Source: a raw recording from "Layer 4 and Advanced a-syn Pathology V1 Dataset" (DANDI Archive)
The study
The authors injected alpha-synuclein preformed fibrils, which seed Lewy-like aggregates, into mouse primary visual cortex (V1) and imaged neuronal calcium there in vivo, in layer 4 at 3-6 months after injection and, in another mouse line, at a later stage.

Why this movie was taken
It is one of many runs collected to follow V1 activity; nobody chose it for what it shows. It is a two-photon recording from a live Scnn1a-Cre:GCaMP8s mouse, 3 months after injection; the file does not say whether the mouse received fibrils or was a control. GCaMP8s, mainly in layer 4 excitatory neurons, brightens when they fire; aggregates are not labelled. The run is labelled DG, read as drifting gratings; stimulus times are not stored. Left: fluorescence, fixed contrast. Right: same field, dF/F against each pixel's 30th percentile in this clip, 0% (black) to +70% (white); fine speckle is noise and embossed edges are tissue motion. The clip is a 59.6 s excerpt (raw frames 68-667 of 1500, 10 Hz), four frames averaged, so 0.4 s per movie frame. Frames were rigidly aligned and smoothed; bleaching was not corrected. Scale unknown; the view may be rotated or mirrored.

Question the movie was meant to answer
Which cells, if any, change their calcium signal during the visual stimulation run, when, and how are any changes distributed across the field and over time?

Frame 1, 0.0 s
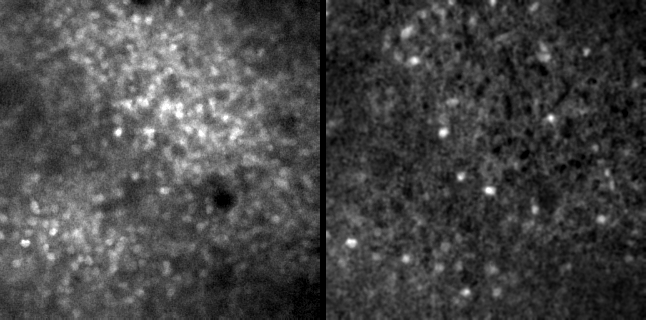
Layer 4 excitatory neurons of V1, the main cortical target of visual input from the thalamus, are already active as the clip opens. About a dozen compact, soma-sized spots stand more than 25% above their own baseline relative to their surroundings, and a similar number do so more weakly, scattered among hundreds of labelled cells. The tissue between them is raised too, roughly 13% above the clip's baseline, so the clip starts within a field-wide elevation rather than in quiet.

In these neurons, thalamic and recurrent excitation drives spikes, spikes open voltage-gated calcium channels, and calcium binding brightens GCaMP8s. In other mouse V1 work, neighbours share tuning only weakly (PMC4974656), so gratings would recruit a scattered set. Spontaneous firing or locomotion-related arousal could look the same, and without stimulus times this frame cannot separate them.

Labelled somata crowd two patches, a large one and a smaller one, with dimmer tissue between; uneven expression, depth or overlying vessels could explain this. The round unlabelled gap beside the larger patch is probably a blood vessel in cross-section. Many cells that are bright in raw fluorescence are not above baseline, so resting brightness here partly reflects indicator level rather than firing.

The run can test which cells fire and whether they fire together. Seeded alpha-synuclein might alter that, but aggregates are unlabelled and this mouse's treatment is unknown.

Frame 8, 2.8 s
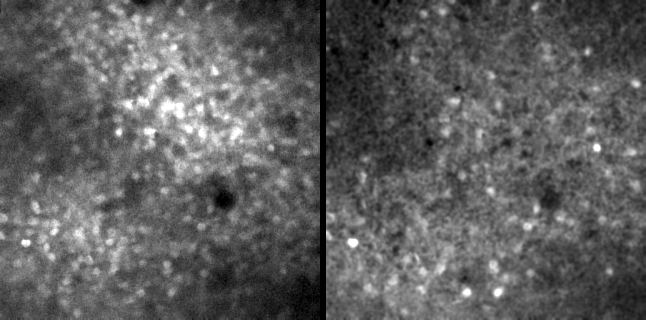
V1's active set is turning over while the diffuse calcium-indicator signal builds around it. Several cells bright at the start fade gradually: one in the larger patch's lower half falls to about a third of its opening level by 2 s, and another, across from the vessel, dims over about 2.5 s. That is slower than GCaMP8s usually decays after a brief burst, so their firing probably tapered rather than stopped at once. Meanwhile, a cell on the far side of the larger patch becomes one of the strongest by 2.4 s, and the bright paired spot in the smaller patch strengthens from 2.0 s. Two somata near the field's edge, beside the smaller patch, hold some of the largest signals; one is steady at about 50% above its surroundings while the other climbs, as expected of sustained rather than single-burst firing.

Tissue between somata, raised from the start, climbs further from 1.6 s and reaches about 24% by 2.8 s, but only about half as much in one corner. The rise is also larger where tissue is more brightly labelled, which argues against uniform stray light. Dendrites and axons of many labelled neurons are a likely source, driven by a stimulus or arousal; a focus shift or blood-volume change could contribute.

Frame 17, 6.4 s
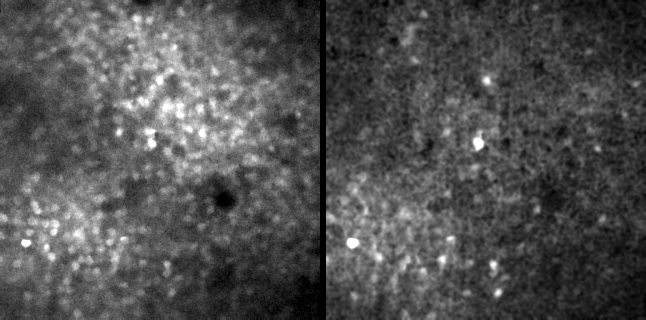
The shared signal peaks near 31% at 3.2 s, reaching the previously quiet corner, then eases to about 20% and stays there to 6.4 s, so V1 remains in a raised state rather than returning to local activity. A plateau of several seconds fits maintained drive or arousal to labelled neuropil better than a single volley, though an optical change cannot be excluded.

Individual neurons follow their own courses within it. The cell on the far side of the larger patch declines over 3-4 s, as if its firing tapers. One of the two somata at the field's edge beside the smaller patch keeps climbing to about 80% above its surroundings at 4.8 s, then falls, while its partner fades steadily; the smaller patch's paired spot stays at the display ceiling, hiding any further modulation. The number of moderately active somata is highest around 4.4 s, spread over both patches.

Between 5.6 and 6.4 s, two somata in the larger patch brighten while most neighbours do not, so selective spike bursts are more likely than motion. By 6.0-6.4 s the diffuse signal is strongest around the smaller patch, about 32% against some 20% on the far side, which suggests additional local drive there, perhaps from a new stimulus or spontaneous activity.

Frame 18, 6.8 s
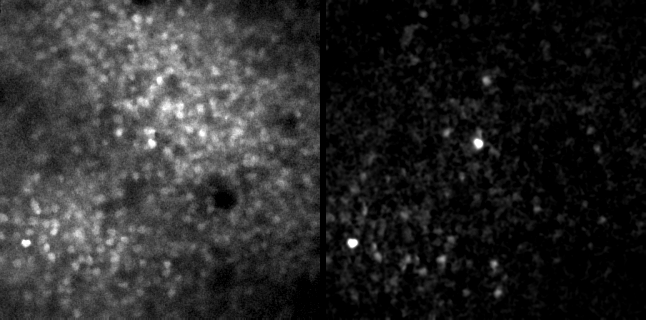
V1's shared signal collapses within 0.4 s, leaving a few neurons active. Tissue between somata falls from about 17% above baseline almost to baseline across both patches and the far side, with the largest loss around the smaller patch.

If this is calcium, synchronous input ended and the many labelled dendrites and axons stopped being driven together. The arrangement of somata is unchanged across the step, which argues against a lateral or axial movement, and the unequal loss argues against a simple dimming of the whole field. The speed is still notable: the shared signal loses more than half its range within one 0.4 s frame, whereas the active somata lose only a small part of theirs, so a fast optical change cannot be ruled out as a contributor.

The brighter of the two somata that rose in the larger patch stays at the display ceiling, as does the smaller patch's paired spot. Their persistence favours continued or very recent firing, rather than a field-wide artefact alone. The larger patch's other soma fades in absolute terms but still stands out from its darker surroundings, and several smaller-patch cells remain faintly visible, so part of their fall probably reflects lost surrounding signal.

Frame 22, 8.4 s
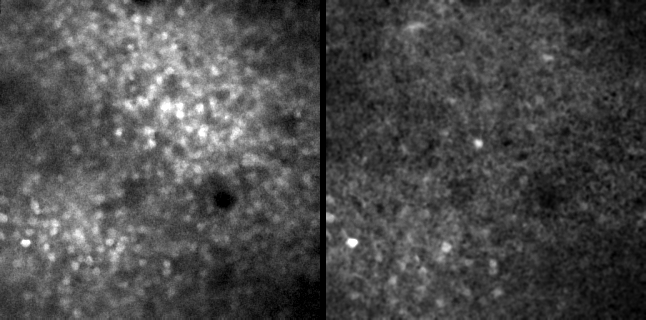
V1's activity splits into two time courses: a few neurons run through their own calcium transients, while the shared signal falls to its lowest so far at 8.0 s and jumps back by about 16 percentage points or more across the field by 8.4 s. The larger patch's bright soma dims step by step through both, consistent with calcium being cleared after its burst. At 8.4 s it is weaker even though its surroundings have brightened. The smaller patch's paired spot dips slightly at 8.0 s but stays strong, so its firing probably continues. A cell at that patch's outer edge rises at 7.2-7.6 s, then fades.

The 8.4 s jump scales with how brightly the tissue is labelled, and somata keep the same positions and relative pattern across it, so movement is not a good explanation. A population volley or an arousal change in labelled neuropil remains possible, as does a change in excitation or detected light that varies over the field. One smaller-patch soma that newly stands out at 8.4 s has probably begun to fire.

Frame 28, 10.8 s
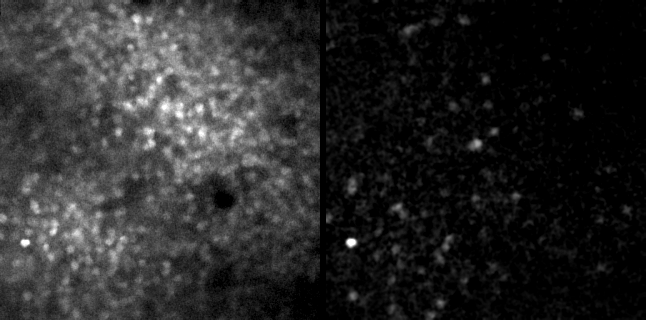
V1 holds a shared signal rise for about two seconds, and individual neurons fire within it at different times. The smaller-patch soma first seen at 8.4 s reaches the display ceiling by 8.8 s, then loses more than half its signal by 10.0 s and lingers weakly, while the tissue around it is still raised. That independent course fits a short spike burst followed by calcium clearance. In the larger patch, the soma whose calcium was clearing brightens again at 10.0-10.4 s, so it has probably fired again; it also looks wider, but slight tissue movement at 9.6-10.0 s could account for that or an adjacent cell may have joined it. By 10.4 s more than a dozen cells are strongly raised, several of them in the smaller patch.

The shared signal eases from about 9.6 s, first on the far side and last around the smaller patch, then collapses by 10.8 s. The plateau and its spatial order fit sustained drive or arousal better than a momentary twitch, and the pattern of somata is preserved through the final drop. About a dozen cells stay above baseline, and the smaller patch's paired spot is still at the ceiling.

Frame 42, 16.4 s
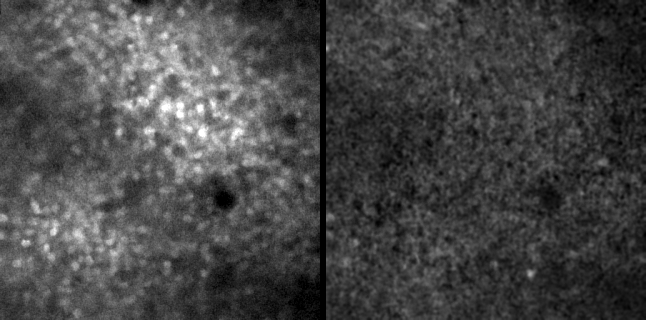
V1's longest-active spot falls silent while the shared signal stays low and flickers. The smaller patch's paired spot, elevated since the clip opened, declines steadily from about 11.2 s, is near its surroundings by 15 s and has merged with them by 16.4 s. The pair remains visible at a lower resting brightness, so calcium clearance after tapering firing fits better than the cells leaving focus. The larger patch's bright soma also fades by about 12.8 s, apart from a weak residue.

At 11.6 s almost the whole field is at its quietest so far, and it is nearly as quiet again at 15.2 s. A soma beyond the vessel brightens from 12.8 s and stays detectable at 16.4 s, while one between the patches stands out only around 13.6-14.4 s, consistent with separate spike bursts.

The shared signal then returns in two short steps. At 15.6 s the larger patch and far side rise 15-20% while the smaller patch barely changes; this is almost gone by 16.0 s, and at 16.4 s a second rise covers the whole field. A rise confined to part of the tissue argues against uniform background light and suits recruited neuropil. Embossing at 13.6 s shows that tissue can move, but the arrangement of somata holds through both later rises.

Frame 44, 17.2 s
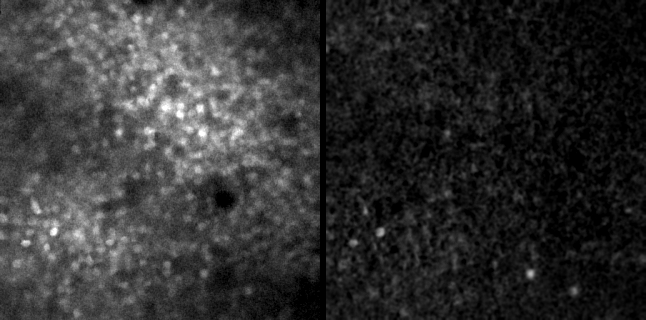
A small set of V1 neurons fires just before the shared signal drops again. At 16.8 s, with the field still raised, the soma beyond the vessel that has stayed detectable since 12.8 s brightens sharply, so it has probably fired a new burst. A second soma near it appears within the same 0.4 s, and at least two smaller-patch cells rise, one apparently the pair that had gone quiet. Their near-simultaneous onset suggests common input, but four-frame averaging cannot show whether they fired in synchrony.

By 17.2 s tissue between somata loses more than half its elevation in one step, to about 5% above baseline, most completely on the far side and least around the smaller patch. All four remain visible. The second soma beyond the vessel is already dimming, consistent with a brief burst, while the brighter smaller-patch cell holds its signal. Local calcium is therefore dissociated from the shared signal once more. Mottling near the smaller patch at 16.8 s shows slight local movement, but the somata keep their pattern across the drop, so movement is an unlikely cause of it.

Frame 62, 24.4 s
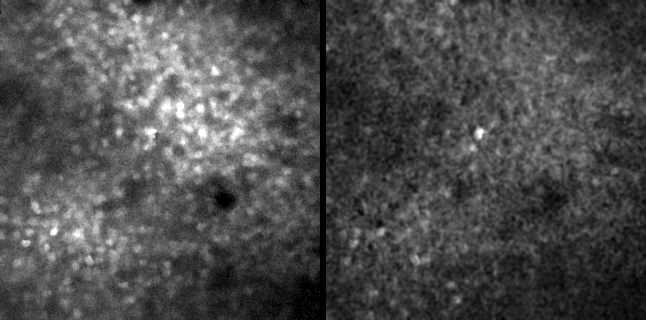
V1's shared signal keeps swinging while a new set of neurons takes over the local firing. From 17.6 to 19.6 s the field alternates between about 8-10% above baseline and almost none on nearly every 0.4 s frame, then stays low until 21 s. The soma beyond the vessel that burst at 16.8 s fades over about 3 s and is weak by 20.0 s; the smaller patch's pair weakens sooner. Another smaller-patch soma, weakly raised from 17.6 s, jumps at 21.6 s, peaks at 22.0-22.4 s and is still visible at 23.2 s, when the field is almost silent. Its independent course supports a spike burst followed by calcium clearance.

After a partial rise at 21.6-22.0 s and that deep trough, the shared signal returns strongly by 24.4 s, most in the larger patch and far side. A soma at the larger patch's edge, weak at 22.0 s and quiet at 23.2 s, reaches the ceiling, with a fainter neighbour, probably firing again.

The uneven 24.4 s rise suits tissue calcium, perhaps driven by gratings or arousal; slight embossing around the smaller patch means movement may affect that area, but the somata elsewhere keep their pattern. The irregular swings do not identify a stimulus rhythm.

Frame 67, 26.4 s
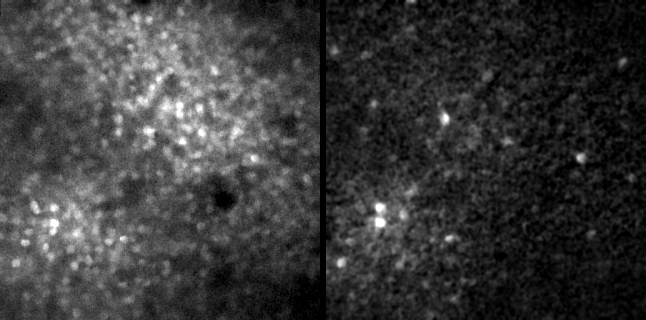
V1's local firing passes from the larger patch to a wider set of neurons as the shared signal drains away. The larger patch's edge soma holds at the ceiling until 25.2 s, then fades with its neighbour over about 0.8 s, as expected when a burst ends and calcium is cleared. Two other somata in that patch appear together at 25.2 s and are already dimming by 25.6 s, so they probably fired short bursts.

The shared signal declines gradually from its 25.2 s peak. From 25.6 s the far side darkens first, while the smaller patch stays raised longer. By 26.4 s about 7% remains over the field as a whole but some 16% around the smaller patch, where two adjacent somata reach the ceiling; one began to rise at 26.0 s and the other within the next 0.4 s. A larger-patch soma also jumps up, and another near the vessel, faint at 26.0 s, strengthens. Such local rises during a field-wide fall favour spiking, perhaps from common input. Embossing at 26.0 s means tissue movement could exaggerate the onset of the smaller patch's pair, but a gradual decline over more than a second is not what a single movement would give.

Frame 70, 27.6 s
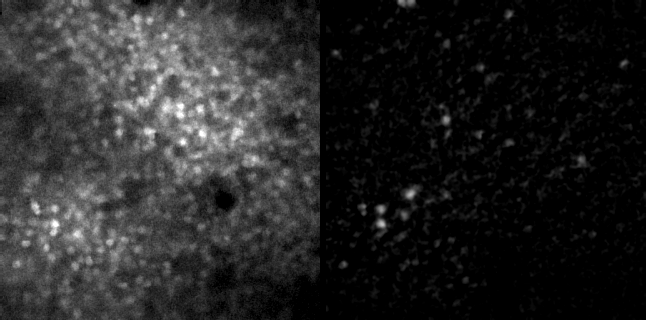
V1's brief volley winds down, and most of its cells clear calcium together. One of the smaller patch's two adjacent somata, the larger-patch soma and the one near the vessel all lose about 40-50% of their signal between 26.4 and 27.6 s, a parallel decline that, after a near-simultaneous rise, fits short bursts from common input. The pair's other member falls only slightly, so it has probably kept firing. The pair stays in place through this decline, so movement alone does not explain its rise.

One smaller-patch neuron goes the other way: the soma on the side facing the larger patch is faint until 26.8 s, then brightens at 27.2 s and holds at 27.6 s as its surroundings darken. It has probably fired about a second after the others, perhaps through recurrent excitation or its own tuning.

The shared signal dips at 26.8 s, recovers to about 9% at 27.2 s, then nearly vanishes across both patches by 27.6 s, a trough comparable to those before the volley but not the deepest of the clip so far. Reduced neuropil drive could explain this, though a fast change in detected light is still possible.

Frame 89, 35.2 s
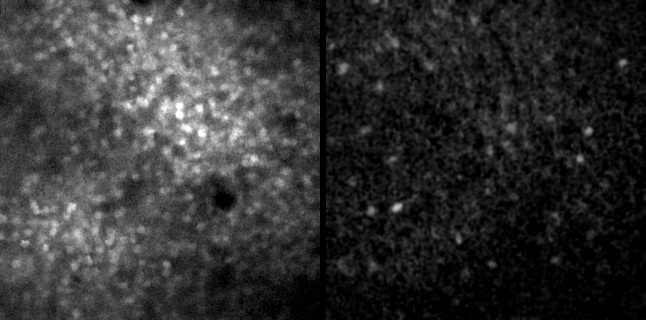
V1 falls quiet, recruits a scattered set of neurons in one short episode, goes quiet again, then recruits a different set. The smaller patch's adjacent pair outlasts the near-total quiet at 28.8 s. One member is fading by then, while the other is at full strength until 29.2 s and is still weakly raised at 30.4 s; that is long for GCaMP8s clearance after one burst, so its firing probably continued.

At 30.0-30.4 s somata scattered across the larger patch, around the smaller patch and beyond the vessel brighten together while the shared signal is only about 5%. Most drop sharply at 30.8 s, leaving a few fading. That shared, brief onset suggests common input to selected cells, and it happens without a large neuropil rise.

The shared signal flickers up to 6% at 31.2 s, is almost absent at 31.6-32.0 s, as low as at 28.8 s, and returns gradually by 33.6 s while few somata stand out. By 34.0 s somata on the far side, beside the vessel and in the larger patch stand out, joined by others at 34.4 s. By 35.2 s the vessel-side cell has faded and the far-side cell has dimmed, while two other smaller-patch somata are bright. This turnover suits selective spike bursts, stimulus-driven or spontaneous.

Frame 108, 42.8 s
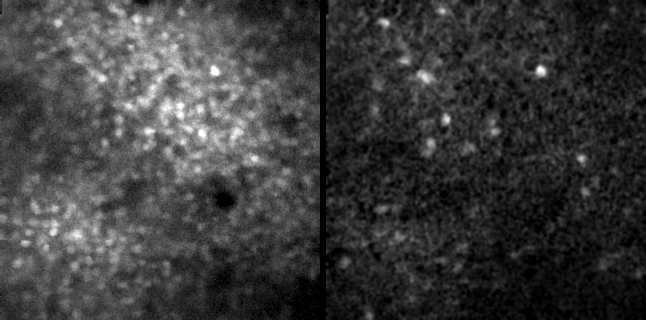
V1's larger patch goes from quiet to the liveliest local firing in several seconds, after a sharp flash of the shared signal. The field drops to near silence at 35.6 s, jumps at 36.4 s, strongest over the larger patch and far side, and loses most of that rise by 36.8 s. Few somata stand out in the flash, and its uneven spread suits labelled neuropil more than uniform stray light. By 37.2-37.6 s the shared signal is nearly gone, most completely on the far side, while several somata in and around the smaller patch remain bright.

Neurons then fire one by one against a quiet field. The soma near the vessel that fired at 26.4 s rises again to about 55% above its surroundings at 38.4 s and decays over about 1.2 s, while a scatter of smaller-patch cells clears by 39.2 s. One smaller-patch soma is strong at 40.0-40.8 s and fading by 42.8 s, and a soma at the far edge of the field flares at 40.8 s. Larger-patch neurons are recruited meanwhile: a few by 40.8 s, more by 42.0 s, and a partly different set at 42.4-42.8 s, when a soma on the patch's far side reaches the ceiling and stands out in raw fluorescence too. This staggered turnover fits bursts spreading through tuned or recurrently connected cells.

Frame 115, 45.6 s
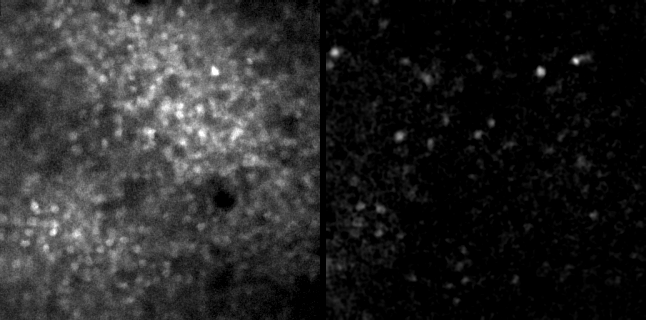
V1's larger patch hands firing from cell to cell as the shared signal drains. The far-side soma that reached the ceiling at 42.8 s keeps its height above its surroundings through 45.6 s; it looks dimmer by then mainly because the tissue around it has darkened. A second soma beyond it, weak at 43.2 s, is bright by 43.6 s and is the strongest of all until 45.2 s, with a short extension that may be a dendrite or an adjacent cell. In the patch's centre, one soma peaks around 43.6 s and fades, while its neighbour, faint at 43.2 s, peaks near 44.8-45.2 s, more than a second later. Such offset courses in adjacent cells suit separate tuning or recurrent recruitment, and cannot come from one shared movement.

The shared signal drops at 44.0 s, partly recovers by 44.8 s and nearly vanishes by 45.6 s, leaving a weak residue around the smaller patch. Embossing at 43.2 and 44.8 s shows real tissue movement, strongest at 43.2 s, where counts of active cells are least secure. The far-side soma stays in place and bright through it, so sustained firing explains that cell better.

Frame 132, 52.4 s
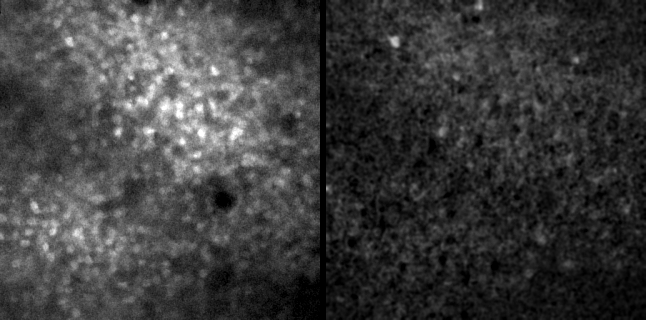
V1 sinks into its deepest quiet so far at 47.6 s, when the whole field falls below its usual baseline, then rebounds twice. The larger patch's far-side soma fades through this trough. The cell beyond it is almost lost at 47.6 s too, but brightens again at 48.0-48.4 s and clears by 50.0 s, so it probably fired a second, smaller burst. A weak shared rise at 48.0-49.2 s favours the far side and then the tissue beyond the vessel, leaving the smaller patch low; that spatial restriction argues against uniform light.

Local firing continues beneath it. Two somata by the smaller patch appear at 48.8 s and persist at 50.0 s, when a soma at the larger patch's near edge, which had faded since 45.6 s, brightens again, probably in a new burst. By 51.2 s, nearly as deep a trough as 47.6 s, almost all are lost: calcium clearance fits, though a lower background or uncorrected bleaching could deepen it.

By 52.4 s the shared signal is back field-wide, strongest over the larger patch and far side. One soma at its edge brightens sharply, also in raw fluorescence, suggesting spiking. A bright-dark pair nearby hints at slight movement, so neuropil recruitment alone remains unproven.

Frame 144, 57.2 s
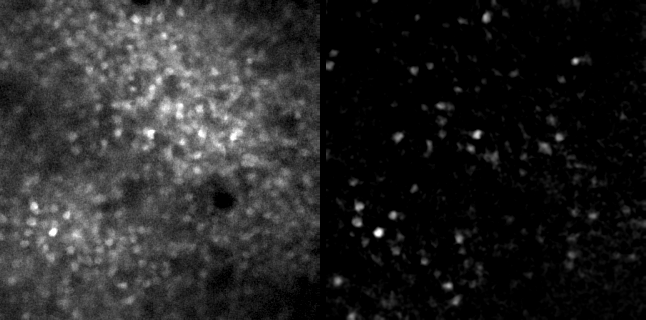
V1 recruits its widest set of neurons in the clip, slightly more than in the opening seconds, and their calcium outlasts the shared signal. Early firing is brief and passes between cells: the edge soma bright at 52.4 s has weakened by 53.2 s, when two other larger-patch somata flare, both largely gone by 54.0 s. Later cells hold longer. The far-side soma strengthens to the ceiling by 54.8 s, again with a short extension, probably the cell noted at 43.6 s. A central larger-patch soma rises from 54.8 s to a peak at 56.0-56.4 s, and a smaller-patch soma, visible from 53.2 s, is still there at 57.2 s. Sustained drive or repeated bursts would explain this.

About 45 somata across both patches stand more than 15% above their surroundings at 56.4 s, while the shared signal is only 6%. It had weakened by 54.0 s, first on the far side, lingered, and nearly vanishes by 57.2 s, leaving more than two dozen somata clearly visible. Recruitment before that last drop favours spiking, possibly from common input. However, blurred, textured frames at 55.6-56.0 s and crisper somata at 57.2 s show genuine movement or refocusing, which could inflate the count.

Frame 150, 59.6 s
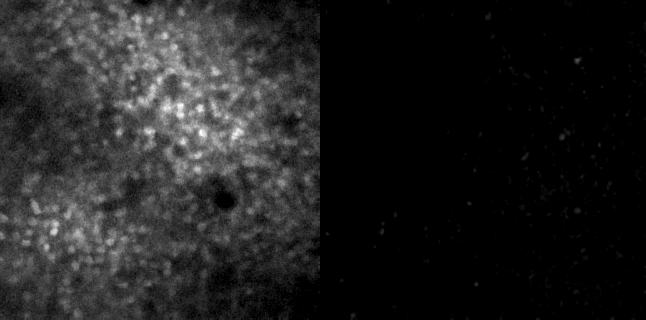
V1's widest recruitment ends, and its neurons decline over about 2 s. A weak shared rise at 57.6 s favours the smaller patch and adjoining tissue; many somata keep their places through it, so refocusing alone does not explain the large set at 57.2 s.

The cells decline on different schedules. The central larger-patch soma is already weaker at 57.6 s, while another at that patch's near edge, raised since 56.4 s, holds until then; the smaller patch's brightest soma stays strong until 58.0 s. Calcium clearance after staggered bursts would explain this. By 58.4 s a weak local residue remains around the smaller patch, but somata there look elongated or doubled, so movement may contribute.

At 59.2 s the whole field is at its lowest of the clip, about 18% under its usual baseline. That dark level hides cells: about a dozen somata still sit slightly above their immediate surroundings, and about five do so at 59.6 s, when faint specks return mainly on the far side and beyond the vessel. Reduced input is plausible, though bleaching or a change in detected light could deepen this trough; the somata keep their pattern, so refocusing is less likely. Across the clip, selective somatic activity is clear, but neither stimulus-locking nor an effect of alpha-synuclein can be assigned.

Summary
Layer 4 excitatory neurons receive thalamic and recurrent input; their spikes admit calcium, which brightens GCaMP8s. Here V1 fires through small, changing sets of neurons beneath an irregular, field-wide signal.

The clip opens active: about a dozen scattered cells are strong at 0.0 s, and tissue between them is already raised. The smaller patch's paired spot stays elevated, declining from 11.2 s and merging with its surroundings by 15-16 s; a soma near the field's edge stays raised for about 8 s. Other neurons show shorter, staggered transients, including cells beyond the vessel at 16.8 s, smaller-patch neighbours at 26.4 s, a scattered set at 30.4 s and larger-patch cells at 40.8-45.6 s. The widest set, about 45 somata at 56.4 s, slightly exceeds the one near 4.4 s and fades by 59.6 s.

The shared signal stays 10-31% above baseline for the first 6.4 s, peaking at 3.2 s. It returns near 8.4-10, 24.4-26 and 52.4 s and in single-frame flashes such as 36.4 s, with deep lulls at 47.6, 51.2 and 59.2 s. It is uneven over the field and scales with labelling, and somata keep their pattern through its largest steps, so uniform stray light and movement are poor explanations for most of it. Neuropil calcium probably contributes; other changes in detected light are not excluded. Movement is real at 43.2 and 55.6-57.2 s.

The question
The movie answers this partly. It shows that selected somata in both patches and around the vessel change calcium, mostly as transients about 1-4 s wide, typically 2 s. Recruitment is scattered, though its balance shifts: the smaller patch's pair dominates at 8.4 s, an edge soma of the larger patch at 24.4 s, and several larger-patch cells at 42.8 s. Both patches are recruited at 56.4 s; few cells remain raised at 59.6 s. Field-wide rises are clear, but their neural origin is not. A run of the same mouse labelled spontaneous shows comparable field-wide swings, so they need not be responses to gratings. Without stimulus times, visual responses and tuning cannot be separated from spontaneous activity or arousal. Unknown treatment and unlabelled aggregates prevent any conclusion about alpha-synuclein.

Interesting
1. The smaller patch's paired spot stays elevated for over ten seconds, while most cells show brief transients. Sustained firing or slow calcium clearance could explain it. The persistence is clear; its cause is uncertain. Targeted electrophysiology with simultaneous imaging would separate these, and post hoc aggregate staining could test any link to pathology.

2. The shared signal can lose more than half its range within 0.4 s while individual somata stay bright, as at 6.8, 10.8 and 35.6 s. Somata here typically take 1-2 s to halve. Local firing may be decoupled from population input, or a fast optical change may dim the field; the somatic pattern does not shift at these steps, so movement is unlikely. I am confident in the dissociation, not its source. A calcium-insensitive red marker, a record of laser power, and pupil and running records would help.

3. Adjacent larger-patch somata peak in succession, at 43.6 and 44.8-45.2 s. Different tuning or recurrent recruitment could do this. I am moderately confident the timing is real, given nearby movement. Repeated gratings with known times, neuropil-corrected traces and holographic stimulation of single cells could test whether the order recurs and whether one cell drives the next.

